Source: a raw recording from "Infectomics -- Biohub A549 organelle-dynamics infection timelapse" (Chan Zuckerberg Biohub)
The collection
Live A549 human lung adenocarcinoma cells carrying fluorescent reporters are imaged in 3D over time on a light-sheet and label-free microscope, uninfected or infected with a flavivirus. With this marker the archive has 9 uninfected fields (well A1) and 45 dengue fields (MOI 5, five wells).

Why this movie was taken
It is one uninfected control field (well A1; no virus or vehicle added), for comparison with the dengue wells. Nobody chose it for an event. Left: fluorescence; green = G3BP1, a cytosolic protein that gathers in stress granules; magenta = pAL40, a viral infection reporter. From general knowledge, not the record, such sensors are anchored in the endoplasmic reticulum and enter the nucleus when cut by the viral protease. Right: label-free phase of the same field, one plane. 67 frames, 30 min apart, about 5 to 38 h after the other wells were infected; 0.227 µm per pixel. Fluorescence is a projection that may not span the cells' whole depth, with gamma 0.7 and fixed contrast; the brightest parts can saturate. Bleaching, drift and focus are uncorrected. Fields of this well can overlap.

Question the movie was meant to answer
Without virus, how do the distributions of G3BP1 and the reporter, and the cells' shape, movement and number, behave over this period?

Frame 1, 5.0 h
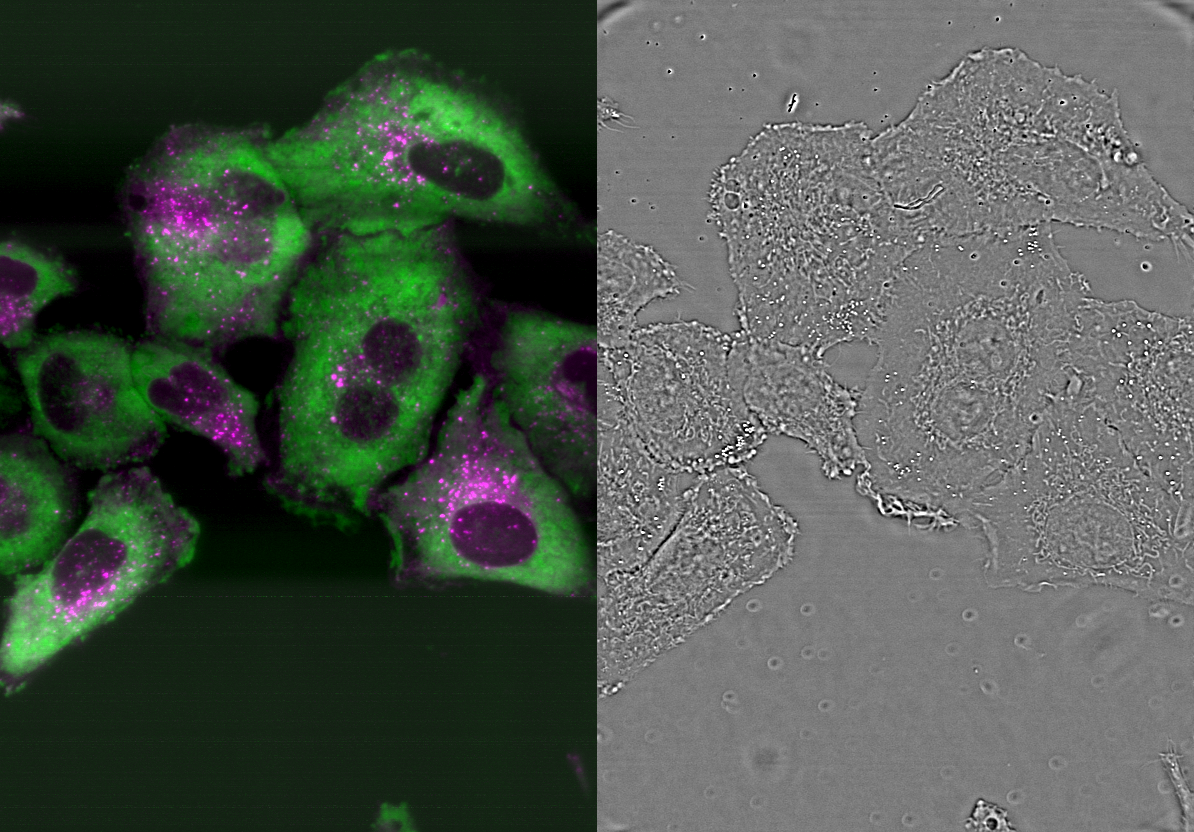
These A549 cells are unstressed, with their translation machinery apparently running normally. G3BP1 is an RNA-binding protein that stays dispersed in the cytosol while ribosomes are busy; when initiation stalls, mRNAs released from polysomes let it condense into stress granules. Here G3BP1 fills the cytoplasm smoothly, leaves the nuclei dark and forms no distinct granules, although its level differs between cells.

The pAL40 reporter is probably tethered to the ER until a viral protease frees it to enter the nucleus. With no virus present, this field sets the baseline for that readout. The reporter is not a clean ER network: it gathers in bright puncta beside the nucleus, most densely in a few cells, perhaps because overexpressed protein is collecting in lysosomes or the Golgi region. Several nuclei also carry a weak haze and a few spots, which may be background, leakage or signal projected from above or below, so faint nuclear signal alone cannot mean infection.

The cells form a loose, well-spread epithelial island with ruffled free margins and open substrate below it, leaving room to migrate and divide. The large central cell holds two nuclei, probably from an earlier failed cytokinesis, which is common in cancer lines. The question now is how much of this changes without virus.

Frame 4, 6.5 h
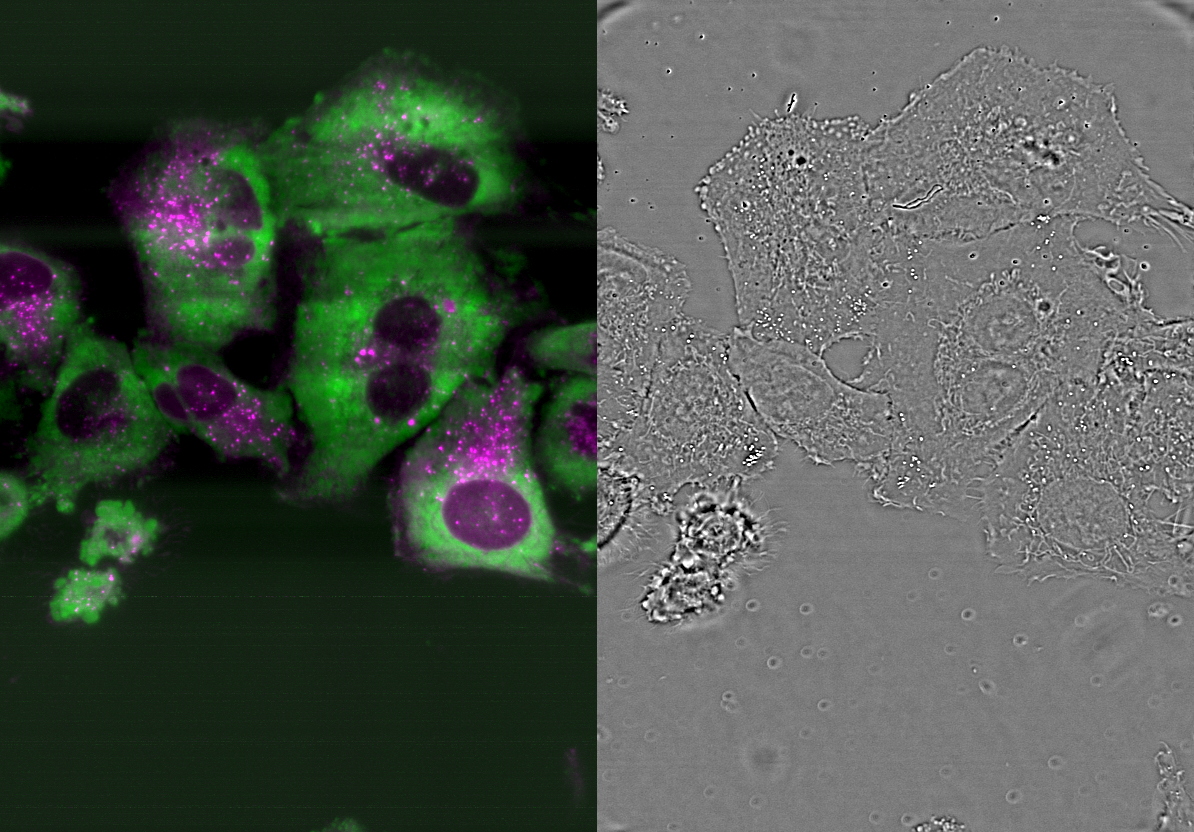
A spread cell at the lower edge of the island has gone through mitosis, so this uninfected population is proliferating. Still flat with an intact nucleus at 5.5 h, it had rounded up by 6.0 h, held by retraction fibres. G3BP1 now reached its interior, where the nucleus had excluded it, as expected once the envelope breaks down. By 6.5 h there are two similar-sized, blebbing bodies side by side, probably daughters in late cytokinesis, when cortical tension is high. Blebbing also suggests apoptosis, but the rounding and paired halves favour division; respreading would settle it. Two edge cells rounded in the same period, one on each side; the right-hand one may also have divided, but it is cut off.

The pAL40 puncta scattered through the rounded cell and appear in both halves, so the compartments holding them are probably shared out. G3BP1 forms no obvious stress granules, even in the dividing cell. One interphase nucleus near the lower margin shows a somewhat stronger reporter haze, again without virus.

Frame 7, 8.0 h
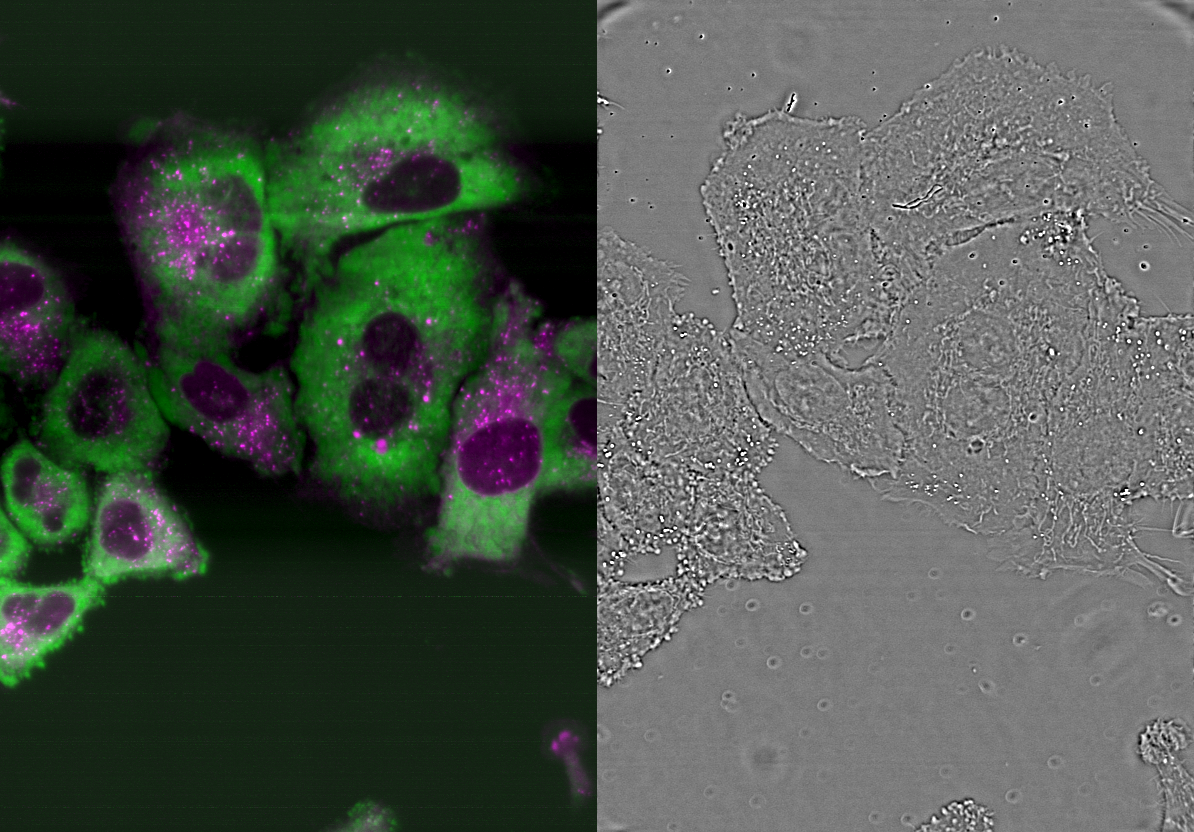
The earlier division is now settled: both blebbing bodies survived and became daughter cells, which makes apoptosis very unlikely. By 7.0 h each had respread around a nucleus, the two still meeting at a narrow point; by 8.0 h they are flat and angular, separated by a gap. Blebbing subsided as they spread, consistent with cortical tension falling and adhesions re-forming. The rounded cell at the left edge probably divided too, since two neighbouring cells lie there from 7.0 h.

G3BP1 is excluded from the daughter nuclei again and still forms no granules, as expected once envelopes have resealed. The daughters inherited pAL40 puncta, which now gather beside their nuclei. Both nuclei also carry a reporter haze, perhaps from loose reporter trapped or imported as the envelopes re-formed. Some daughter nuclei look lobed, common early in G1.

The strongly hazed interphase nucleus by the lower margin keeps its signal as its cell narrows and its nucleus shifts inward, supporting a virus-independent background.

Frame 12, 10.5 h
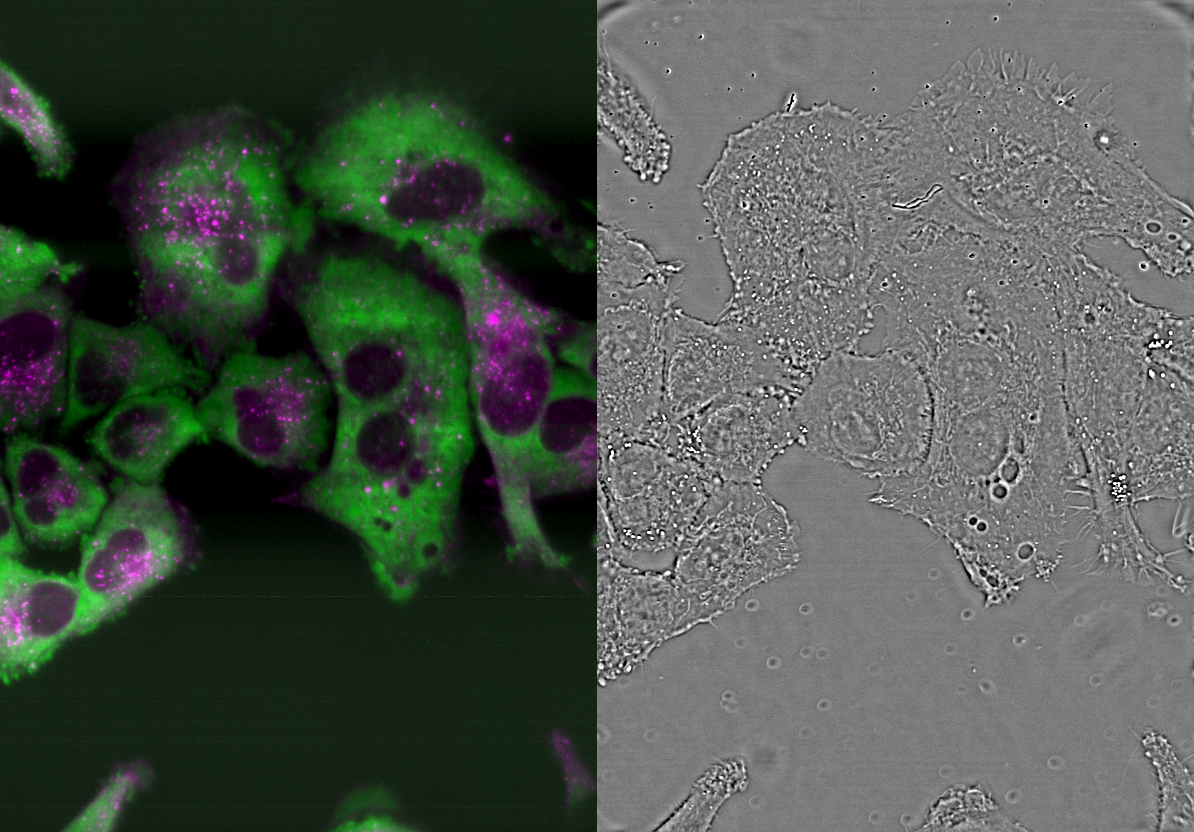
The island has added another division, and the large binucleate cell is probably taking up fluid by macropinocytosis. A flat cell beside the left-hand group rounded up between 8.5 and 9.0 h, was two daughters by 9.5 h, and both were spread among their neighbours by 10.5 h. Its dimmer G3BP1 while round may partly reflect height outside the projection.

The binucleate cell's vacuoles come in short pulses. Vacuoles near its lower margin at 8.5 h are gone by 9.0 h, when that edge ruffles strongly; half an hour later a fresh cluster lies just behind the ruffle. The same order had appeared earlier, with ruffles at 5.0 and 7.0 h followed by vacuoles at 5.5 and 7.5 h. Ruffles folding back and sealing off fluid would explain this. The vacuoles are clear in phase and exclude G3BP1, and some later lie nearer the nuclei. Reporter signal in or against one could mean fusion with endolysosomes, but overlap in projection is possible. The cell meanwhile narrows and extends a pointed protrusion onto open substrate.

Its neighbour with the hazed nucleus thins further, and other cells migrate into view at the periphery. G3BP1 still forms no clear granules, so neither division nor vacuolation has triggered a visible stress response.

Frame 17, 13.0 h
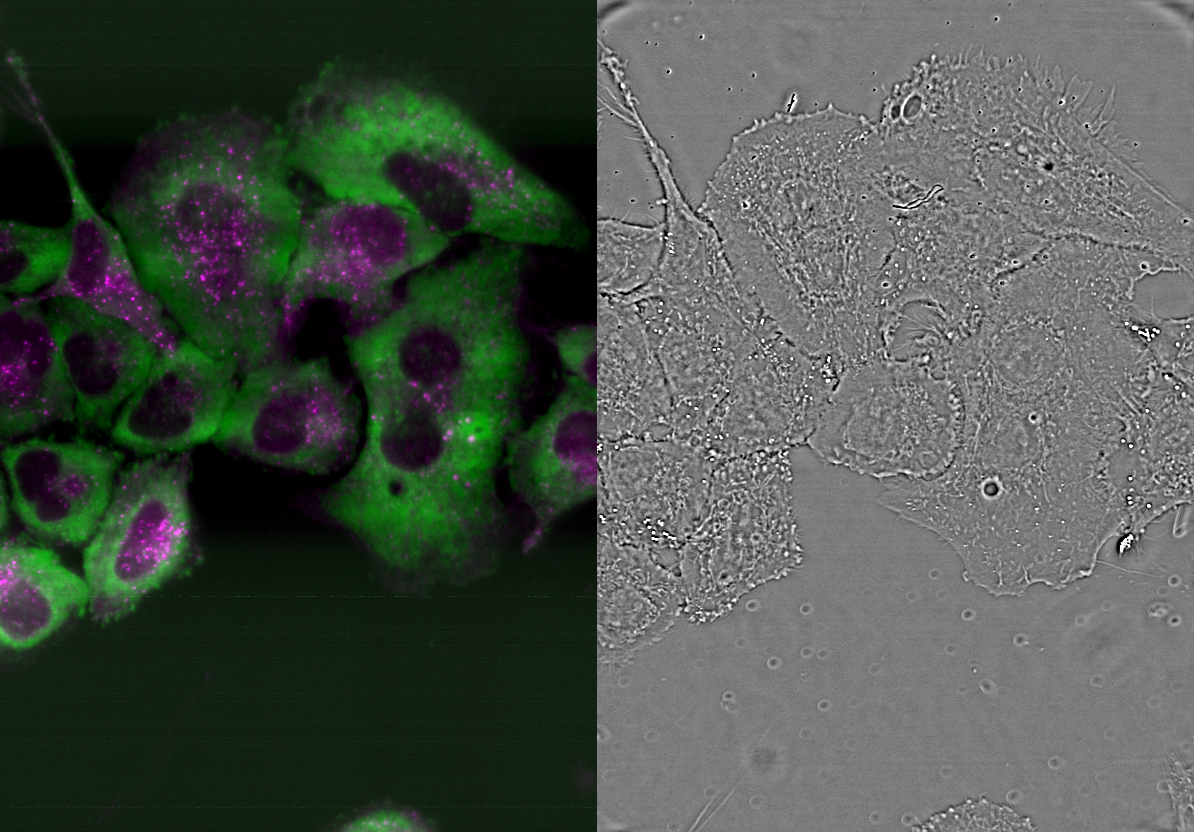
The island is rearranging by migration, with no new division visible. The thinned cell with the hazed nucleus pulls in its long tail by 11.5 h, slides up past the binucleate cell and wedges between two upper neighbours by 13.0 h. Its nuclear reporter haze persists, so this virus-free background survives large shape changes. An elongated cell also joins from the upper left, touching the island at about 11.5 h and drawing its nucleus in by 12.0 h behind a thin tail, probably still held by adhesions.

The binucleate cell replaces its pointed protrusion with a broad, ruffling lamellipodium and spreads into the space its neighbour left. Its vacuoles come and go, ending as one prominent vacuole, which fits macropinosome turnover better than progressive damage.

In the upper-left cell, reporter puncta loosen from a compact cluster to surround and overlie the nucleus, so the compartments are mobile. G3BP1 remains diffuse; a few spots bright in both channels beside the binucleate cell's lower nucleus are probably lysosomal or autofluorescent, but granules there cannot be excluded.

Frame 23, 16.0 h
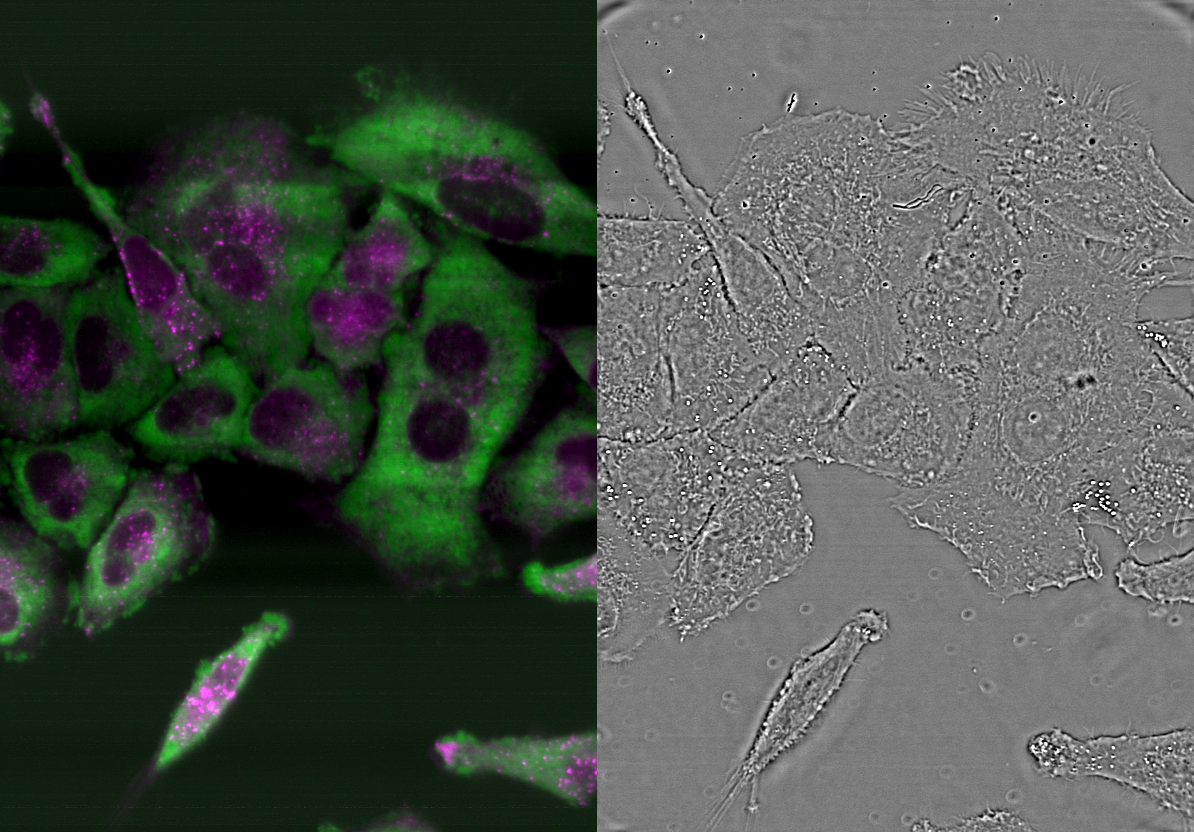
The cell carrying the strong reporter haze has divided, so that virus-free nuclear background belongs to a viable, cycling cell. Wedged between its neighbours, it contracts from 13.5 to 14.0 h, is rounded at 14.5 h, forms two refractile bodies by 15.0 h, and respreads as two daughters by 16.0 h. Their G3BP1 and reporter nearly vanish at 15.0 h and then recover, which fits cells standing above the projected depth rather than losing protein. Both daughters keep reporter signal over and beside their nuclei; mixing after envelope breakdown could spread loose reporter to both.

The binucleate cell clears its prominent vacuole by 14.0 h, along with the nearby spots bright in both channels, so both were transient. G3BP1 forms no clear granules.

Two solitary cells crawl in from below and the right behind blebby, ruffling fronts; the first trails retraction fibres. The elongated newcomer at the upper left shortens its tail, probably as rear adhesions release.

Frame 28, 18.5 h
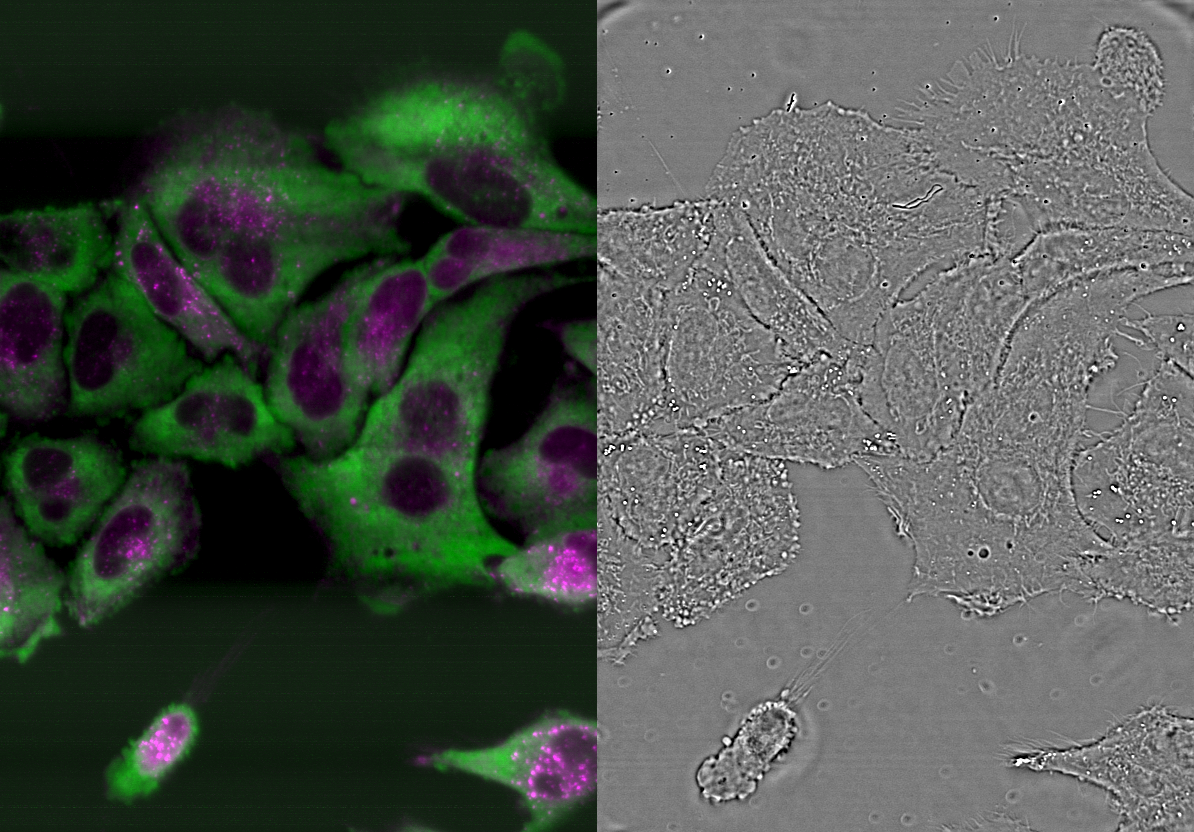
The solitary cell from below meets the island and reverses, a response resembling contact inhibition of locomotion. Its front reaches the binucleate cell by 17.0 h, and its nucleus moves up close behind by 17.5 h. By 18.0 h it has let go, shortened and grown a blebby front at its former rear; by 18.5 h it is compact and retreating, retraction fibres marking its path. Contact probably suppressed protrusion and shifted contractility to that side, though failed adhesion or elastic recoil could contribute.

The daughters of the strongly hazed cell have slid apart and elongated. One retains a clear nuclear haze, while the other's lobed nucleus looks dimmer than its cytoplasm, so the background may partition unequally after division. The upper-left newcomer releases its tail by 17.0 h and wedges among its neighbours.

The binucleate cell's new vacuole enlarges by 17.0 h, then shrinks, again favouring macropinosome turnover. G3BP1 stays diffuse, even in the recoiling cell, and no new division is visible.

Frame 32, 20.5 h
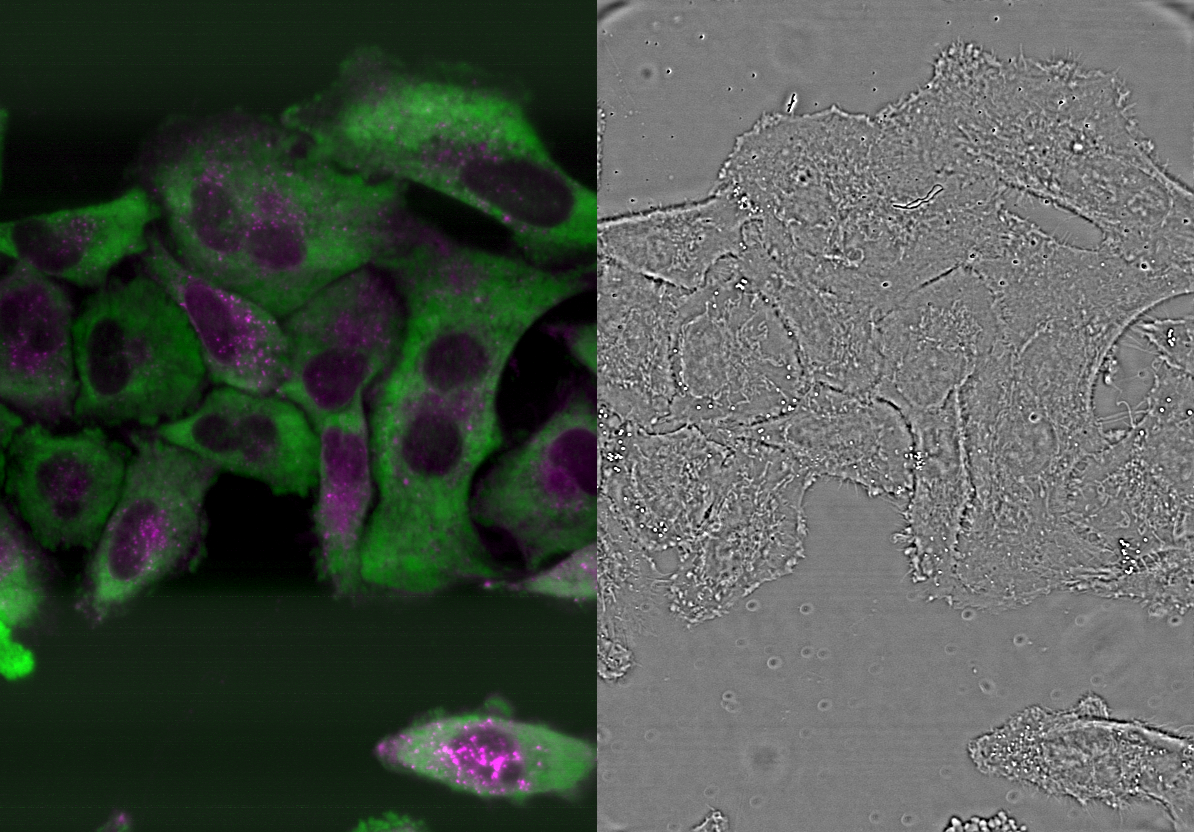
The island is exchanging neighbours by migration, with no complete division visible. The two daughters of the strongly hazed cell go separate ways: the lobed-nucleus daughter leaves to the right by 20.0 h, while the hazed one slides down beside the binucleate cell and reaches the free margin by 20.0 h. The binucleate cell yields its lower-left edge and spreads upward into the vacated space, so the cells probably keep their contacts loose enough to slip past one another. The hazed daughter carries its nuclear reporter signal through this squeeze, extending the virus-free background.

The solitary cell keeps retreating and is almost out of view by 19.5 h, leaving only retraction fibres, so its turnaround was more than a brief recoil. The other solitary cell moves farther in as its thin leading process thickens.

The binucleate cell's vacuoles again appear, shift and clear. G3BP1 remains without clear granules; a bright, blebby body at the left edge at 20.5 h is cut off, so contraction, rounding or entry cannot be distinguished.

